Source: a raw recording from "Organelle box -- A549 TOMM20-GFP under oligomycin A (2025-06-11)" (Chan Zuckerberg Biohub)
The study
Live A549 human lung adenocarcinoma cells, with TOMM20 (mitochondrial outer membrane) endogenously tagged with GFP, were given oligomycin A (0.5 or 5 µM), which blocks mitochondrial ATP synthase, or the vehicle DMSO. Imaging on a spinning-disk confocal began 3 h or 21 h after treatment, with nine fields per condition.

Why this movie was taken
It is one of nine fields of uninfected cells given 0.5 µM oligomycin A 21 h before the first frame; nobody chose it for what it shows. Top left: TOMM20-GFP. Top right: brightfield, one plane. Bottom left: nuclear stain (DAPI channel). Bottom right: merge, GFP green and nuclei magenta. Only 3 frames, at 21, 22 and 23 h after treatment, so cells can move, divide or detach unseen between them; there is no frame from before treatment. Scale 0.349 µm per pixel. GFP is a maximum projection that may not span the cells' whole depth. Fluorescence is reduced in size, with gamma 0.7 and fixed contrast; the brightest parts can saturate. Bleaching, drift and focus are not corrected. Fields of one well may overlap and are not independent replicates.

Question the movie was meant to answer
What do the mitochondria, nuclei and overall shape of these cells look like 21 to 23 h after 0.5 µM oligomycin A, and does anything change between frames?

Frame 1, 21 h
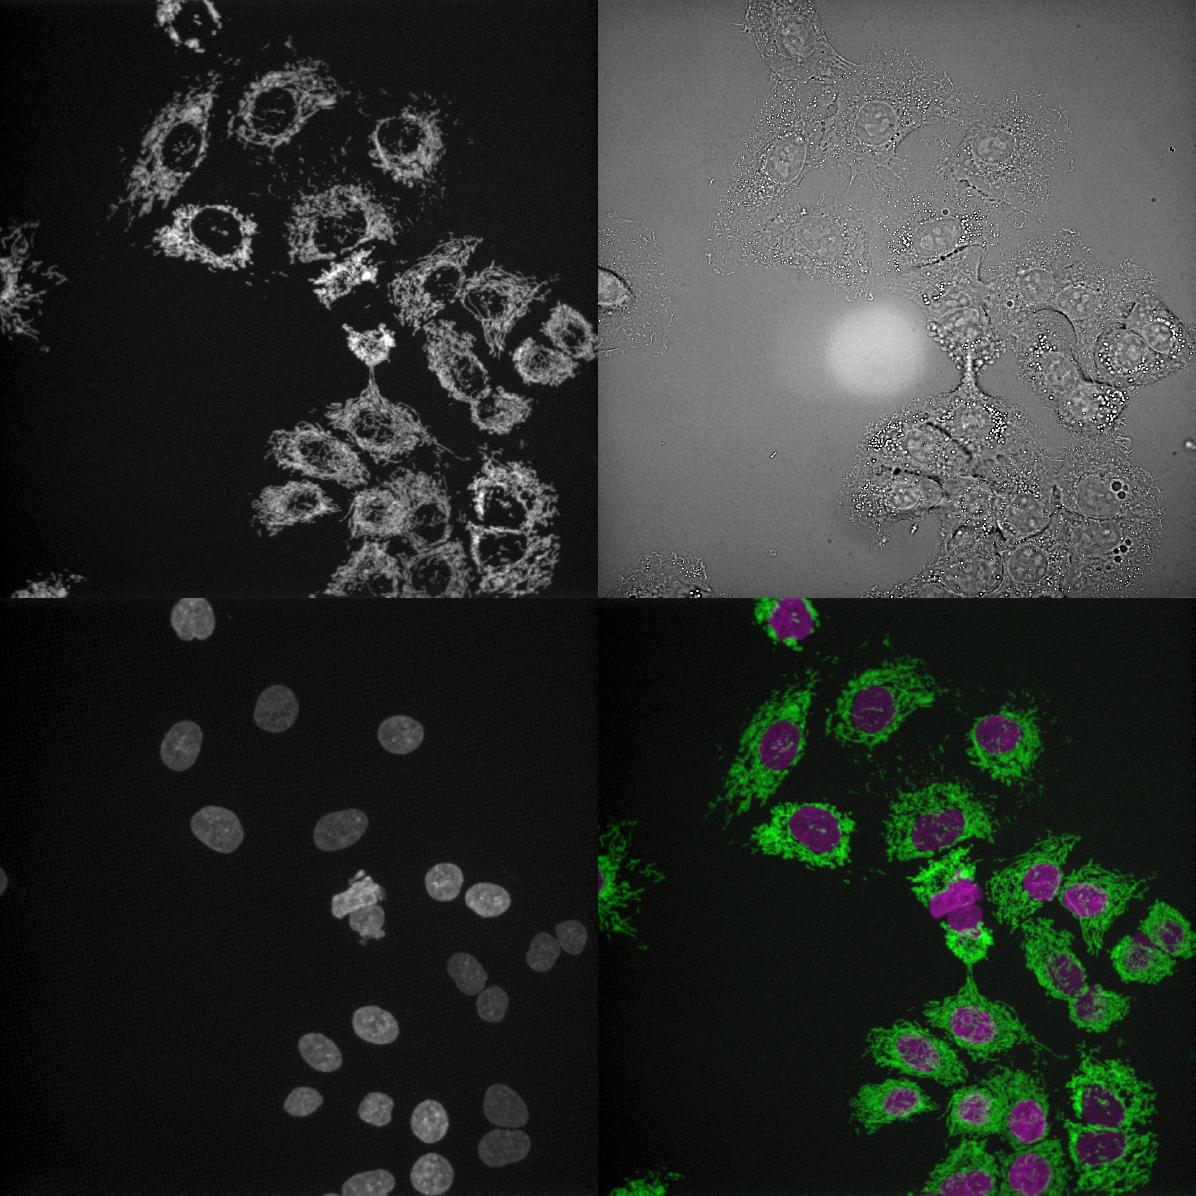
These A549 cells carry GFP on TOMM20, an import receptor of the mitochondrial outer membrane, so the signal maps mitochondrial shape and distribution, not ATP output or membrane potential. Normally, respiration pumps protons out across the inner membrane and ATP synthase lets them back in to make ATP, while fusion and fission remodel the network. Oligomycin blocks the synthase's proton channel. In other cells this slows respiration, raises membrane potential and shifts ATP production to glycolysis; prolonged stress can activate OMA1, which cleaves OPA1 and favours fragmentation.

After 21 h, most cells remain spread and attached with smooth oval nuclei, so there is no widespread death among the cells still here; glycolysis is probably sustaining them. Their mitochondria form dense perinuclear meshes that still include long, curving tubules, clearest in the far-left cell, the lower cluster and the cells right of centre, while several upper cells have shorter rods and isolated pieces toward thin margins. A DMSO field of the same age is no more tubular, so this field gives no sign that 21 h of drug fragmented the network. Refractile granules, probably lipid droplets or vesicles, crowd many cells, and a few larger vacuoles lie beside a pair of nuclei in the lower cluster.

One exception, in the middle of the group, has two touching, irregular nuclei, the upper staining more strongly, with small satellite pieces and dense mitochondria gathered at opposite ends. Nucleolus-like bodies inside both suggest interphase nuclei rather than mitotic chromosomes, perhaps after an abnormal division, though nuclear damage is possible.

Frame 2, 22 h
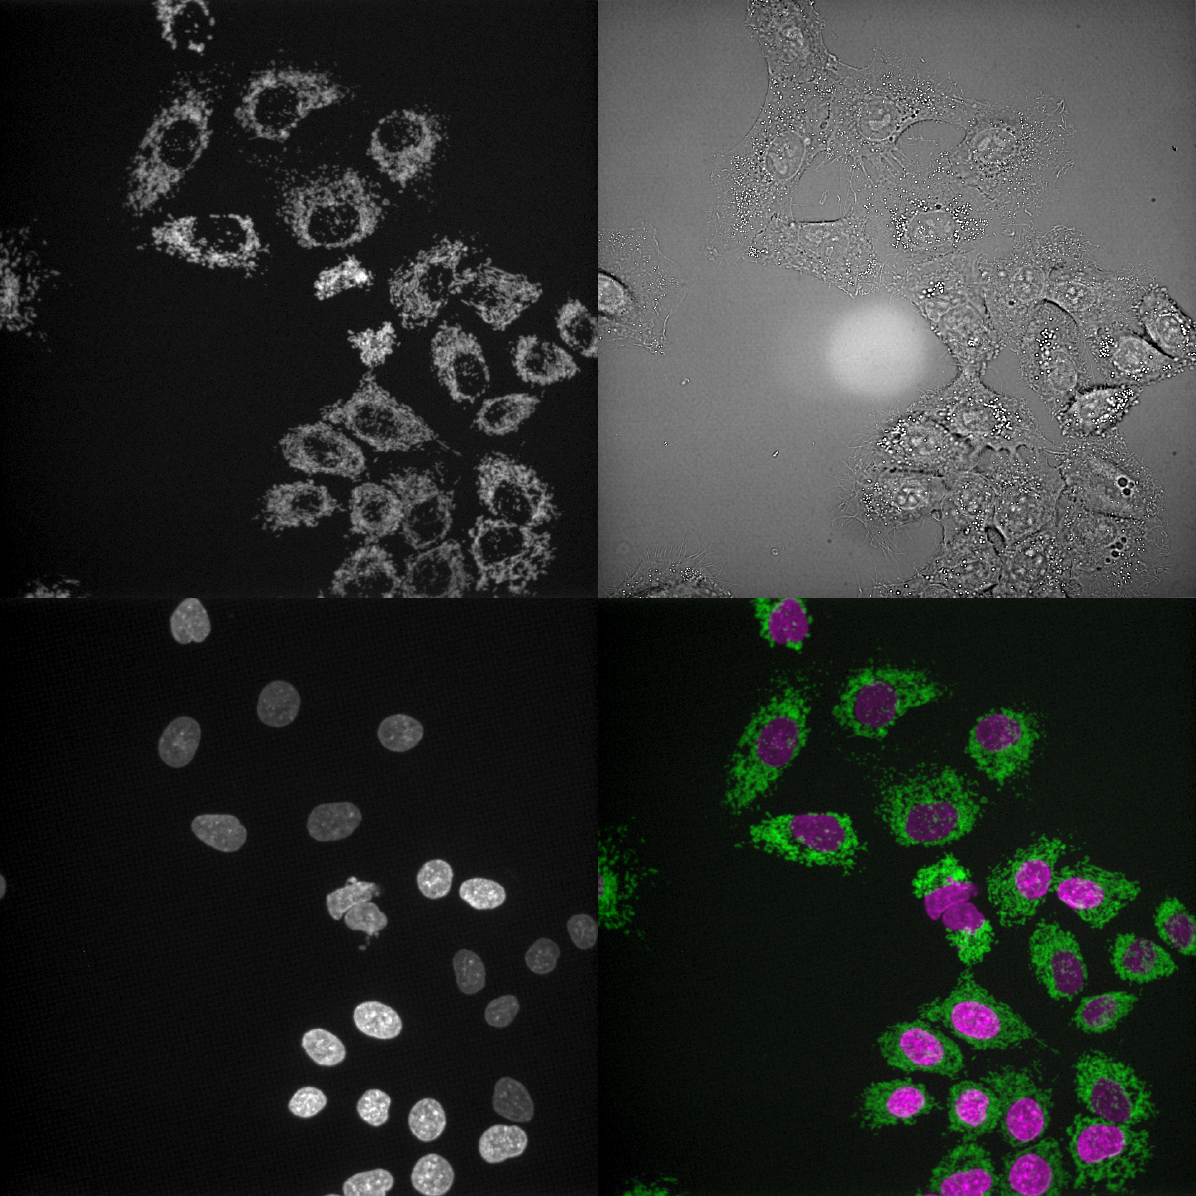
Mitochondria in nearly every cell broke into shorter pieces during this hour. The cell at the far left shows it best: its long peripheral tubules are now scattered dots and short rods, and fine detail elsewhere is as sharp as before, so blur is unlikely; the cell pair right of centre keeps some tubules. Fission is outpacing fusion, probably through DRP1-driven division, OPA1 cleavage or both. Because oligomycin had already acted for 21 h, such a synchronous shift may reflect imaging light or handling stress. A DMSO field imaged from 3 h also fragments within its first hour, so the drug is not required; a DMSO field of this age changes little over the hour, so inhibited ATP synthase may sensitise cells. The dimmer TOMM20 signal may be bleaching or thinner fragments rather than lost protein.

The cells remain attached, but some are already contracting. One lower-right cell has pulled in, with a thick dark rim and small blebs beginning while its nucleus is still dim, and the left margin of the lower cluster has drawn back, leaving fine retraction fibres. Nuclear stain rises roughly 1.7- to 5-fold in about ten of 22 nuclei, mainly the lower cluster, but those nuclei stay oval and nearly full-sized, arguing against pyknosis. Uneven dye uptake or efflux, for example by ABCG2, is a plausible cause; ABCG2 exports Hoechst in an A549 derivative (PMC3756282).

The paired irregular nuclei persist in a spread cell, making ordinary late division less likely and a misshapen or binucleate interphase state more likely.

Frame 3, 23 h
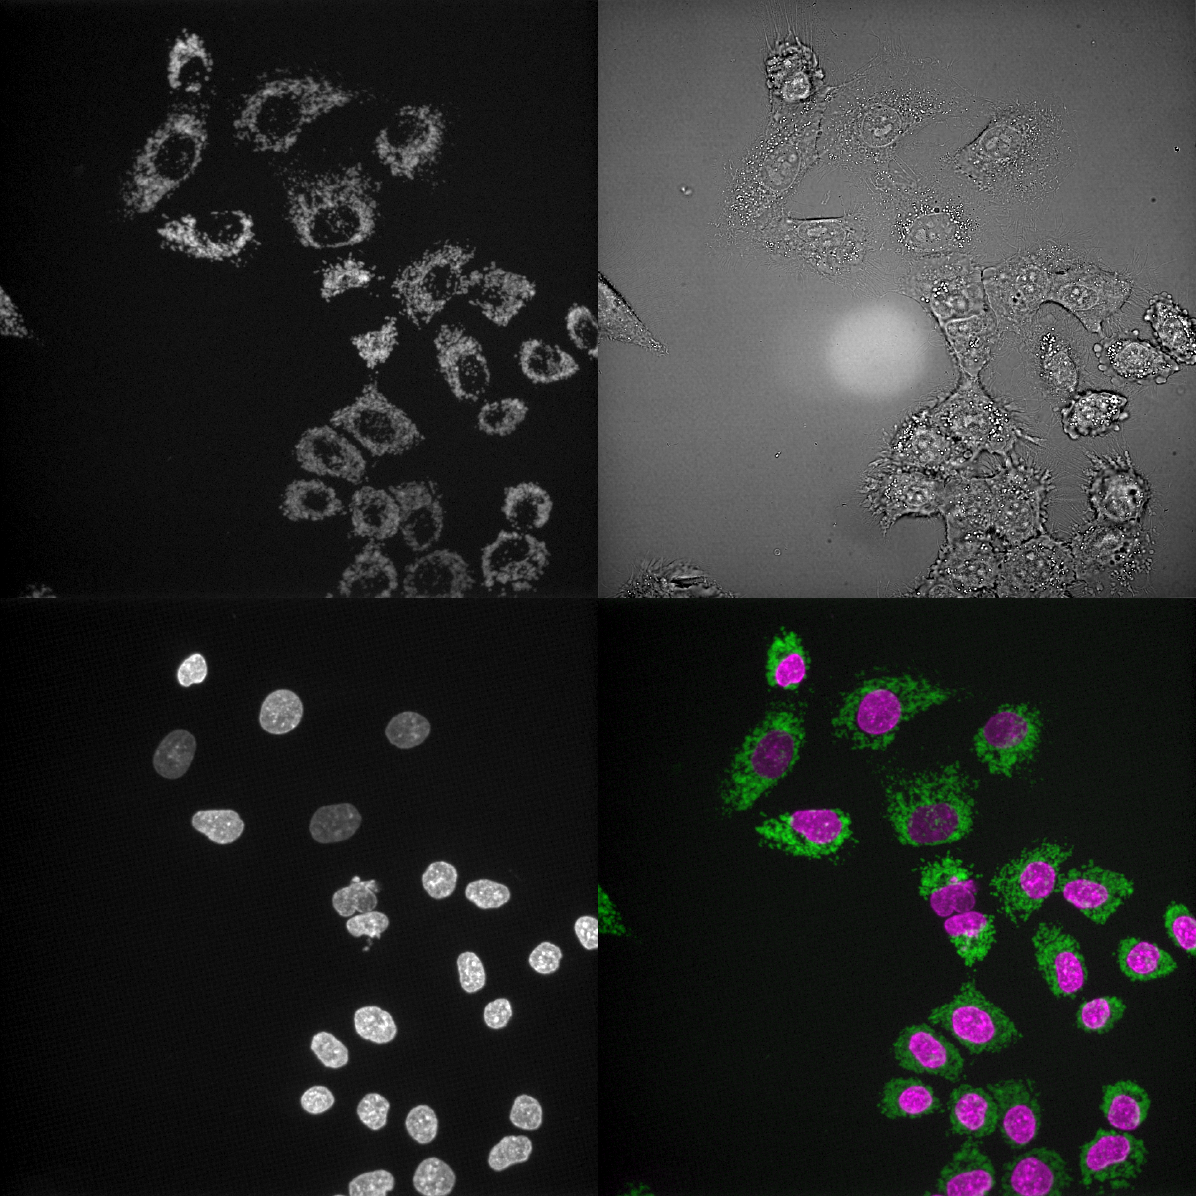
Contraction, confined to a few cells an hour ago, now involves many, which are pulling in and losing their grip on the substrate. The top cell and the lower-right cells have contracted, trailing spike-like retraction fibres, the far-left cell has withdrawn its broad sheet into a narrow point, and the right-hand cells are covered in blebs; actomyosin contraction with weakening adhesions is probable. Their mitochondria remain fragmented and are drawn in around the nucleus, with no sign of network recovery.

Bright nuclear staining has spread to most cells. Several nuclei, notably the top one, have shrunk with coarser chromatin, so condensation is plausible for them. Shrinkage alone cannot explain the brightness: total stain per nucleus has risen about fourfold or more in several cells, including a still-spread upper cell whose nucleus kept its size, so dye entry or failing efflux must contribute. No nucleus has broken into apoptotic fragments, so the mode and certainty of death remain open. A DMSO field imaged from 3 h also rounds, blebs and brightens by its third frame, so oligomycin is not needed for this decline, although the DMSO field imaged from 21 h is only mildly affected.

Of the paired irregular nuclei, the lower has brightened well past its partner, reversing their earlier order, while the upper barely changed. A sharp boundary between them in brightfield and this independent dye uptake favour two adjoining cells, perhaps abnormal daughters, over one binucleate cell.

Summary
Respiration pumps protons across the inner mitochondrial membrane, and ATP synthase uses their return to make ATP. Oligomycin blocks that return; glycolysis can then sustain many tumour cells, while fusion and fission keep reshaping the network. TOMM20-GFP reports the network's shape, not its energetic state.

At 21 h these A549 cells were mostly spread, with oval nuclei and perinuclear meshes that included long tubules and short rods. By 22 h fission had outpaced fusion in nearly every cell, leaving mostly dots and short rods; most cells stayed spread, but one lower-right cell and the margin of the lower cluster had begun to contract, and nuclear stain had risen in a subset. By 23 h mitochondria were still fragmented. The top, far-left and many right-hand and lower cells had contracted, with retraction fibres or blebs, and several nuclei were smaller with coarser chromatin; other upper cells stayed spread. In most cells mitochondria changed before shape, but the first contractions fell in the same hour as fragmentation, so a strict order is not shown. DRP1, OPA1 cleavage and actomyosin contraction are probable participants, none of which was measured.

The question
The movie answers the descriptive question clearly for this field, but not the causal one. At 21 h mitochondria are partly tubular, nuclei mostly smooth and cells spread, much like a DMSO field of the same age. Much changes afterwards: fragmentation and the first contraction between 21 and 22 h, then widespread contraction, blebbing and nuclear shrinkage between 22 and 23 h, with bright nuclear stain spreading from a subset to most cells. Whether cells are dying stays open, because no nucleus breaks into apoptotic fragments. The vehicle fields point away from oligomycin as sole cause: DMSO cells imaged from 3 h also fragment, contract and brighten over their three frames. DMSO cells imaged from 21 h change much less, so the drug may worsen a stress from light, dye or handling. Only one field per DMSO time was compared, so this remains a suggestion.

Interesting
1. Fragmentation was nearly synchronous after 21 h in drug, suggesting a new trigger, perhaps phototoxicity sensitised by blocked ATP synthase. Median nuclear stain rose about two- to fourfold in this and three other oligomycin fields, twofold in the DMSO field from 3 h and about 10% in that from 21 h. Fragmentation is fairly certain, its trigger is not. Compare DMSO and drug at several light doses, with and without nuclear dye, plus never-imaged wells fixed at 23 h; test DRP1 inhibition or OMA1 loss.

2. Nuclear brightening is not tightly tied to contraction. Two neighbours right of centre brightened by 22 h yet stayed largely spread at 23 h, whereas a nearby cell had contracted by 22 h while its nucleus was still dim, and brightened only later. Falling dye efflux may precede, accompany or follow injury; moderate confidence. Test an ABCG2 inhibitor, ATP sensor, impermeant dye and caspase reporter.

3. The paired irregular nuclei, with small satellite pieces and mitochondria at opposite ends, persisted for 2 h; only the lower then brightened strongly, and a sharp boundary appeared between them. They could be daughters of a faulty division; low to moderate confidence. Image from before treatment with histone, lamin and membrane markers, comparing frequency with DMSO.

